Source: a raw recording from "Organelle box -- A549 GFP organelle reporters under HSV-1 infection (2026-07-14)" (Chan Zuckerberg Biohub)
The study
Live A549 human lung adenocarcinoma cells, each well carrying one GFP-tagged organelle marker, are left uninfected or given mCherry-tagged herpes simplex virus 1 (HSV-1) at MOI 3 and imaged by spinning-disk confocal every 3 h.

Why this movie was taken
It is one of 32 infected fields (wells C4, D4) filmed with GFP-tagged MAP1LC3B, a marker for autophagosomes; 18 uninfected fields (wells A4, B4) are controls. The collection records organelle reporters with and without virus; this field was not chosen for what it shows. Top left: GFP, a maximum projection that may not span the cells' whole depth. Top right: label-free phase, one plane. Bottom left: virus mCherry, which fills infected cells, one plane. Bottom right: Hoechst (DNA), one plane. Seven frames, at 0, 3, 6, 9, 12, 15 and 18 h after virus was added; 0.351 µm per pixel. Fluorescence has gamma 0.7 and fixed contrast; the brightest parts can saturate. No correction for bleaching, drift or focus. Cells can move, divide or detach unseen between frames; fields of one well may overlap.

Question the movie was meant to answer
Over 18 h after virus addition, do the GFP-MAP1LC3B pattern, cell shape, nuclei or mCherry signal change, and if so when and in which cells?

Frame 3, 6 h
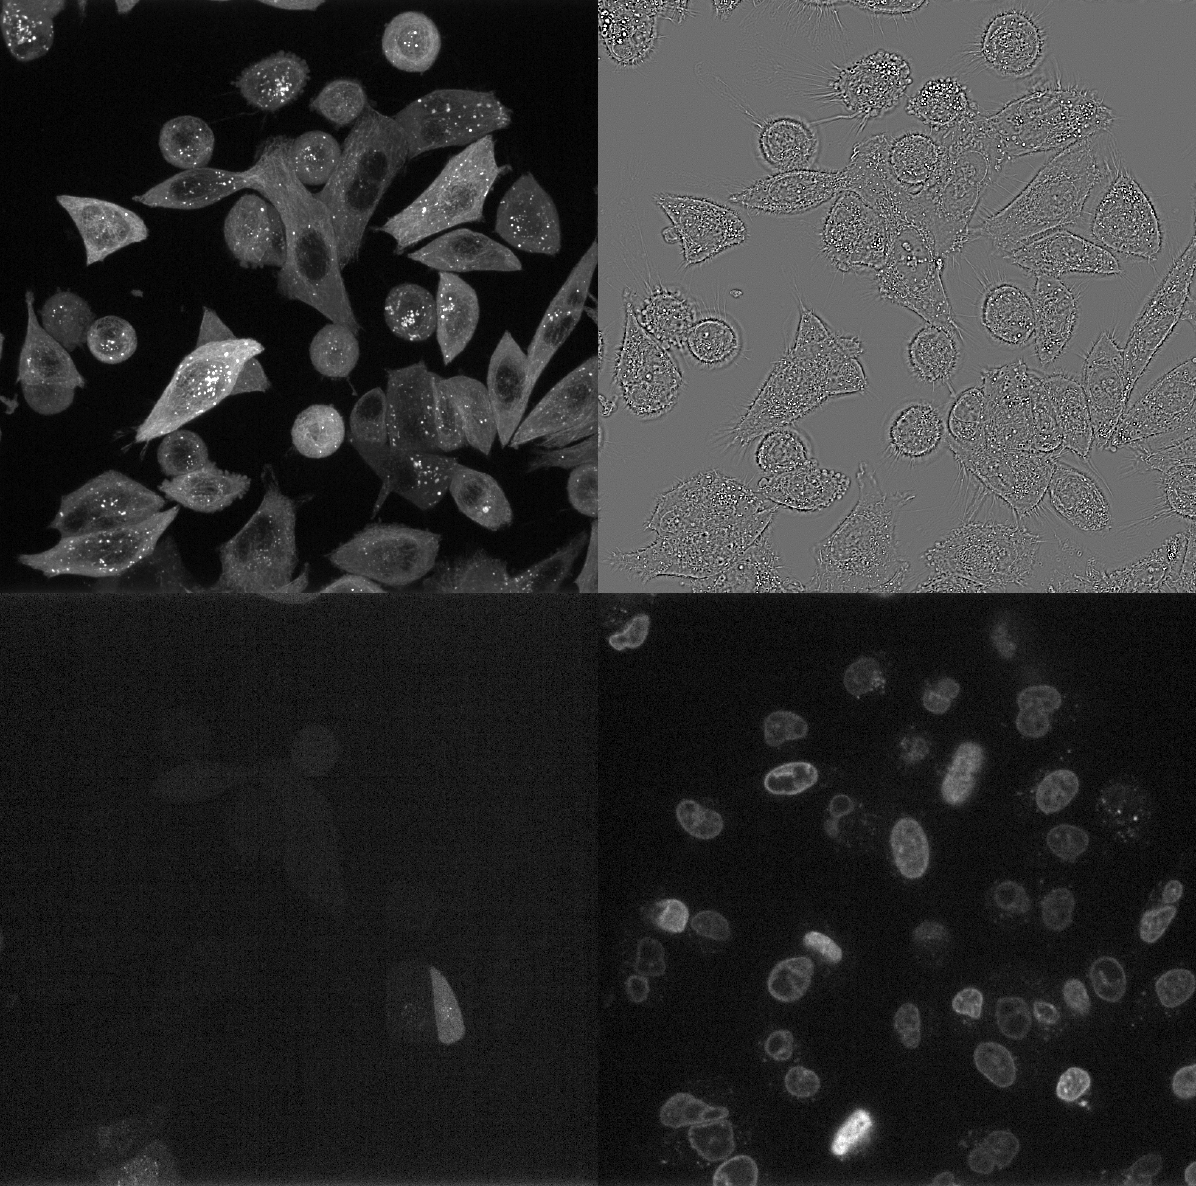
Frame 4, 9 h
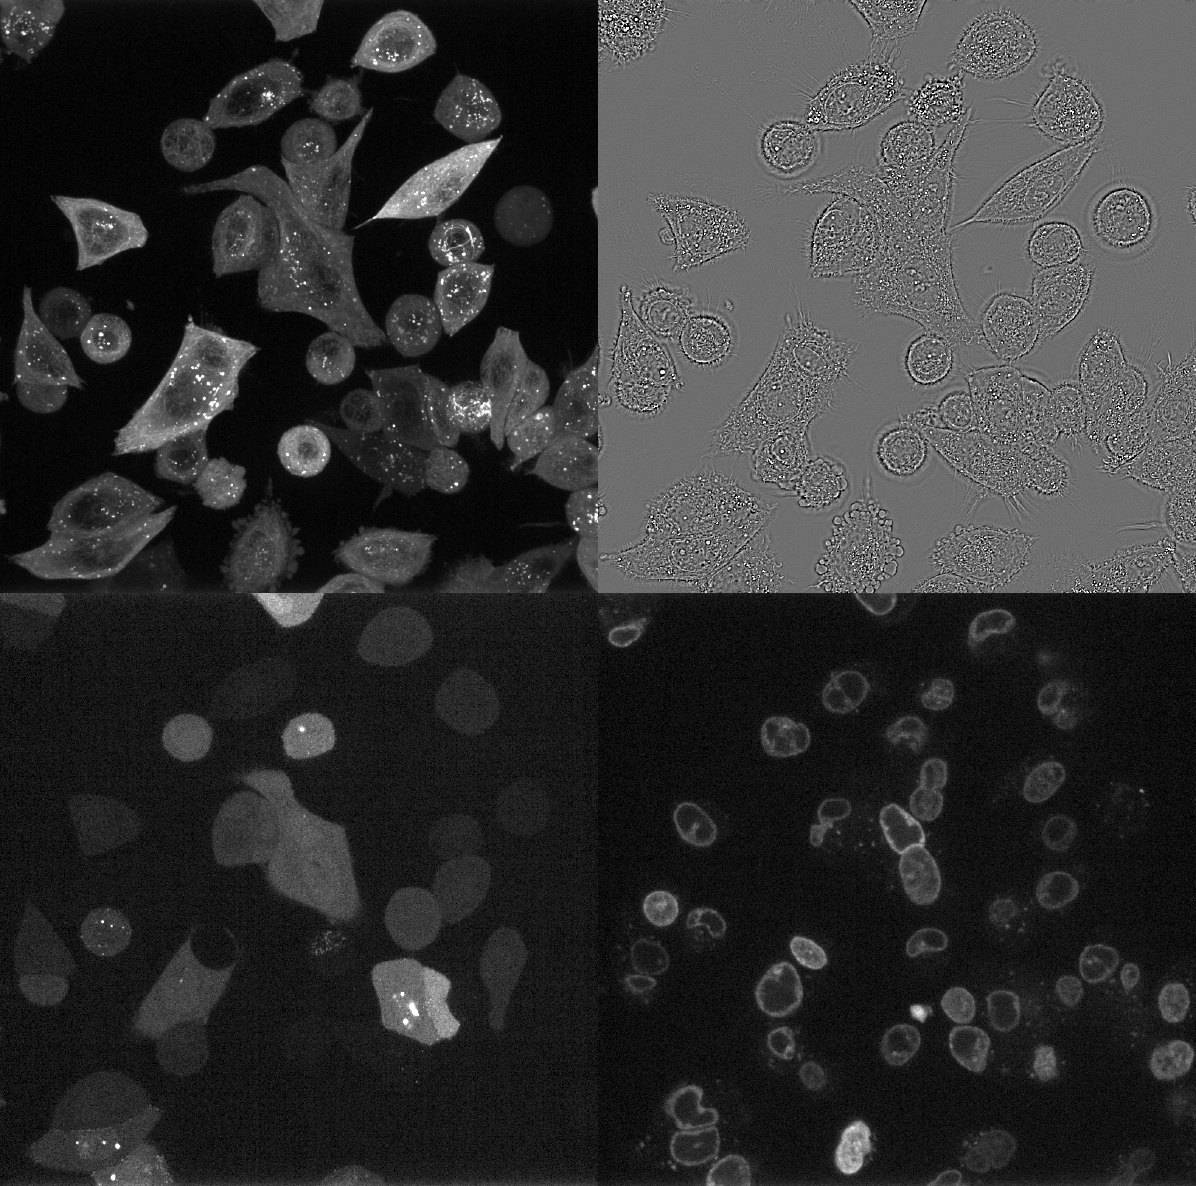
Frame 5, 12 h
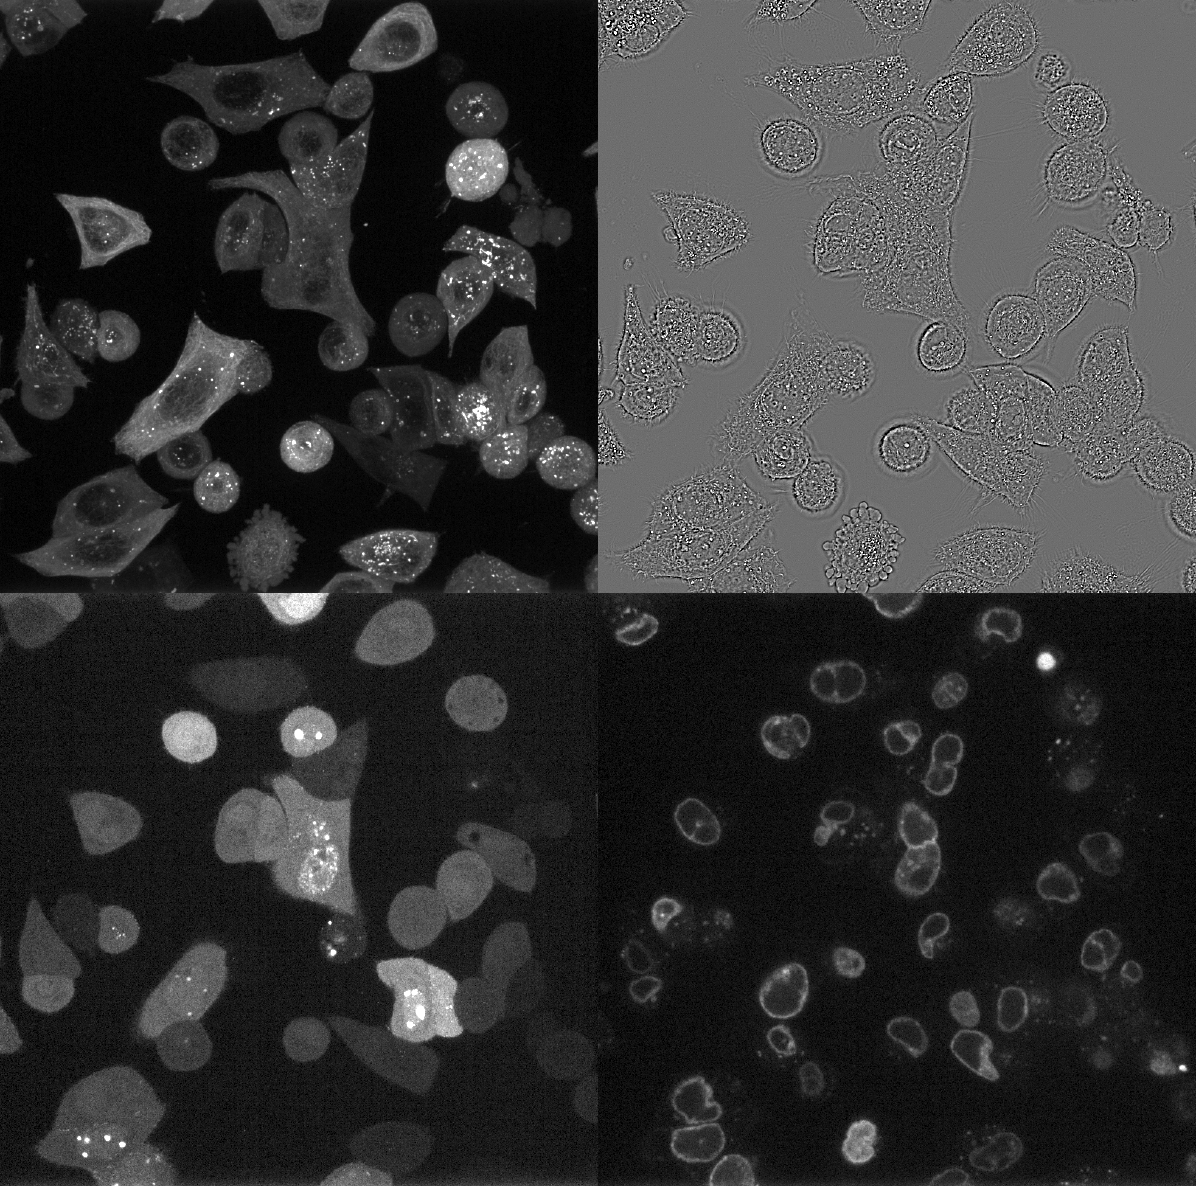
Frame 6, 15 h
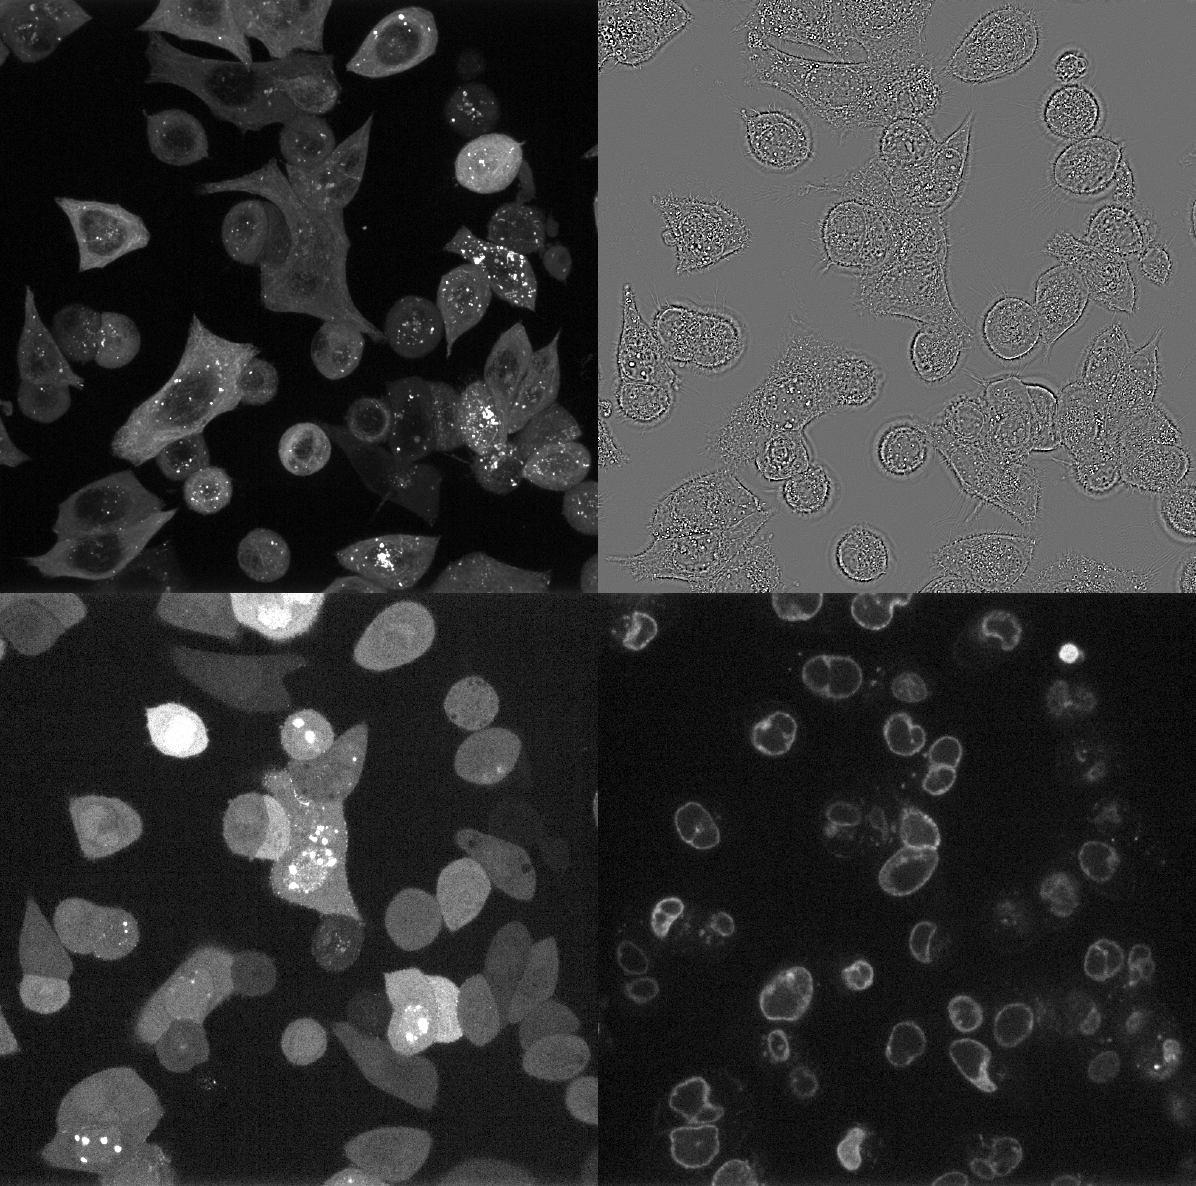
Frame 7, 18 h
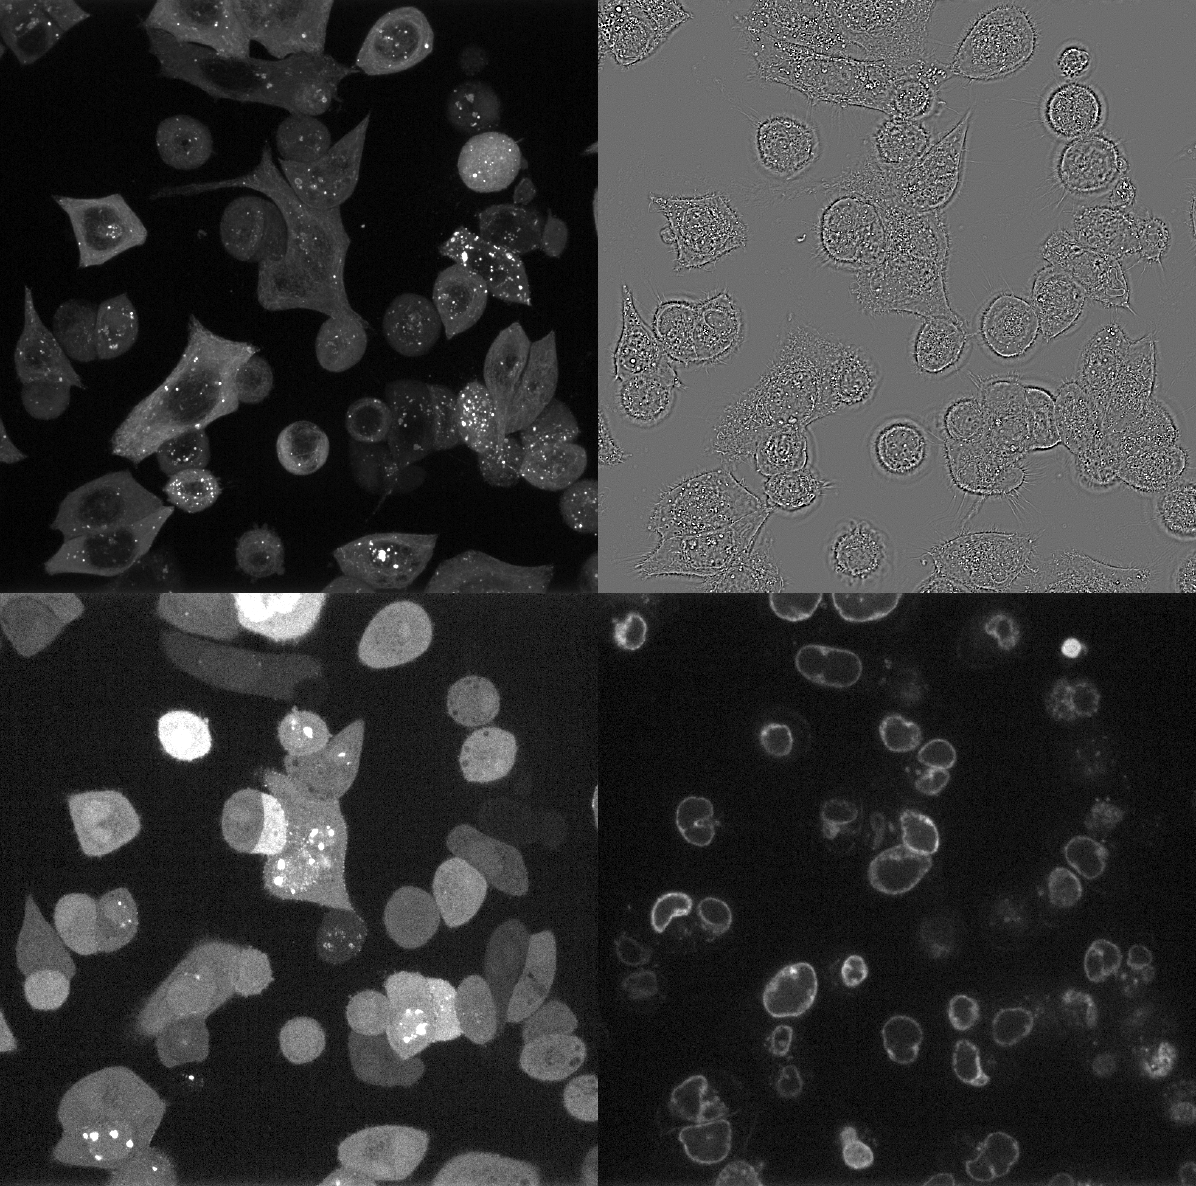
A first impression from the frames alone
Probable two-cell syncytium whose two nuclei enter the mCherry-body stage together, while other touching neighbours stay separate. Seen: between 6 and 9 h a neighbour is lost and a second nucleus appears in the central cell. mCherry is continuous across the cell at 9 h, and bodies lie over both nuclei at 12 h and enlarge by 15 h. Abutting cells, including the crescent-shaped one, keep abrupt mCherry borders through 18 h. Known: HSV-1 glycoproteins can fuse cells. Inference: a shared cytoplasm could synchronise nuclei that began at different chromatin stages, with the less marginated nucleus catching up. That the neighbours did not fuse suggests a limiting partner-specific condition, such as timing of glycoprotein display, contact area or receptor level.

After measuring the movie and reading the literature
Two herpes-infected cells probably merged into one
Between 6 and 9 hours after herpesvirus was added, one infected lung cell very probably merged with an infected neighbour, and both nuclei then developed bright viral-reporter spots within the same three-hour gap, but this single pair cannot show that sharing a cytoplasm made their timing match.

The key tests are incomplete. Fusion needs a membrane label or stacks, which these files lack. Synchrony needs many fused and touching-unfused pairs; only this pair and 8 other close pairs could be followed, and those 8 gave one single onset and no joint onset, too few to decide.

What is seen is one merger in one of four infected fields. HSV-1 makes glycoproteins that can fuse cells. Up to 6 h a central cell has one nucleus, and a spindle-shaped cell touches it by a thin tip. The spindle cell's nucleus is already rimmed and knobbed, and its cytoplasm has bright GFP-MAP1LC3B puncta. At 9 h the spindle cell is gone and a matching nucleus lies in the central cell. It measured 183 µm² in the spindle cell at 6 h and 178 µm² in the merged cell at 12 h, against 230-243 µm² for the resident nucleus. No second outline is visible through 18 h, and cytoplasmic mCherry is equal within about 8% at 15-18 h, while an adjoining pair keeps a sharp border.

Some measurements weaken this. The partners had nearly equal mCherry before merging, so an overlap could look continuous. At 9 h the upper nucleus was slightly brighter than the lower (47.1 against 42.5) and the neck brighter than the lower cytoplasm (46 against 36). The GFP view is a projection, and mCherry and DNA are single planes. Fusion is therefore likely, about 80%, not shown.

Both nuclei gain mCherry bodies between 9 and 12 h at thresholds of 0.3-0.5, but the lower nucleus is later at 0.6 or 0.7. At 12 h their bodies differ in form, and the lower nucleus is still poorly marginated (rim/centre 1.36, reaching 3.73 at 15 h; a second score shows a slight earlier rise, 1.32 to 1.64). Elsewhere 2 of 31 nuclei began in that interval, so coincidence is uncommon, but the pair was chosen because it looked synchronous, and similar infection age explains it equally simply. A shared cytoplasm as cause is untested.

The full sequence was absent from three other infected fields; two hold ambiguous mergers. Two uninfected controls show no mCherry or bodies and no recognised merger, although binucleate cells occur.

The nearest paper opened, PMC5962101, reports HSV-1 syncytia and partner preferences. The merger is thus a case of a known kind; only the nuclear timing is left, resting on one pair. Why neighbours stayed separate was not testable.

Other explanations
1. The left cell lies over or under its neighbour, unfused (about 14%). For: single-plane mCherry and DNA, no membrane label, partners equal in mCherry at 6 h, slight unevenness at 9 h. Against: no second outline in phase or mCherry from 9 to 18 h, whereas the adjoining round/crescent pair shows one.
2. The central cell was already binucleate and the left cell detached (about 4%). Against: one GFP hole and one Hoechst nucleus at 0-6 h; size match.
3. Non-viral fusion or rejoining of sister cells (about 10-15% of fusion cases). For: tips touch from 0 h; binucleate cells exist in uninfected wells. Against: nuclei differ in size.
For the timing: (a) independent onset in two cells of similar infection age (about 60%): equal mCherry at 6 h; (b) shared viral proteins (about 25%): joint onset, but different body form and chromatin at 12 h and threshold dependence; (c) change of focal plane (about 15%).
Bodies before margination in the lower nucleus is not unusual: 21% of 118 body-positive nucleus-frames, not independent, score below 1.5.
Why neighbours did not fuse: untested; timing, receptor, contact or overlap cannot be separated.

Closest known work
NEAREST, opened: PMC5962101 (passages). HSV-1 strains KOS, 17 and F; salubrinal drives massive syncytia, and fusion rises with MOI, which the authors take to suggest that infected cells prefer infected partners, as with gKsyn mutants; gBsyn mutants prefer uninfected neighbours. Same: HSV-1 fusion among infected cells. Differs: syncytia defined by 3 or more nuclei, drug or mutant driven, Vero cells in the passages seen; no nucleus-by-nucleus timing in those passages. Left as new: only the body-onset timing in one merged pair.
PMC8472851, opened (passages): review of gB, gD, gH/gL and gK in fusion. Same: mechanism. Differs: no paired-nucleus time course in passages read.
PMC13556964, opened (passages): review of syncytium-forming HSV-1. Same: syncytia. Differs: therapy-focused in passages read.
PMC7948757, opened (passages): dual reporter HSV-1, asynchronous progression between cells. Same: asynchrony. Differs: no syncytium passage returned.
PMC9262197, opened (passages): HSV-1 organelle remodelling; no passage on virus-fused cells returned.
PMC8673650, PMC6832731, PMC5378911, not opened (abstracts): chromatin margination in HSV-1. Same: rimmed DNA. Differs: abstracts do not mention fused cells.

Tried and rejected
First body detector found bodies in uninfected controls; discarded and recalibrated until both controls gave none. Hand-drawn GFP and puncta sums looked conserved, but the outlines fit poorly; not used. The 9 h upper-nucleus area leaked; not used. First close-pair tally merged 'one' and 'both' through a coding error and was replaced by a check. That test had 8 comparison pairs and only 1 onset, so it cannot support or refute synchrony. Apparent mCherry equalisation in two other fields may be reporter rise or overlap. Linking misses nuclei moving more than 20 px.
Display and data handling: gamma was inverted before measuring; drift is about 6 px or less per interval. Saturation affects body brightness, not their presence. The GFP maximum projection could stack two cells into one outline, so it cannot prove fusion; single-plane mCherry and DNA could hide or reveal bodies with focus. No averaging or splicing would create a lost cell and gained nucleus.

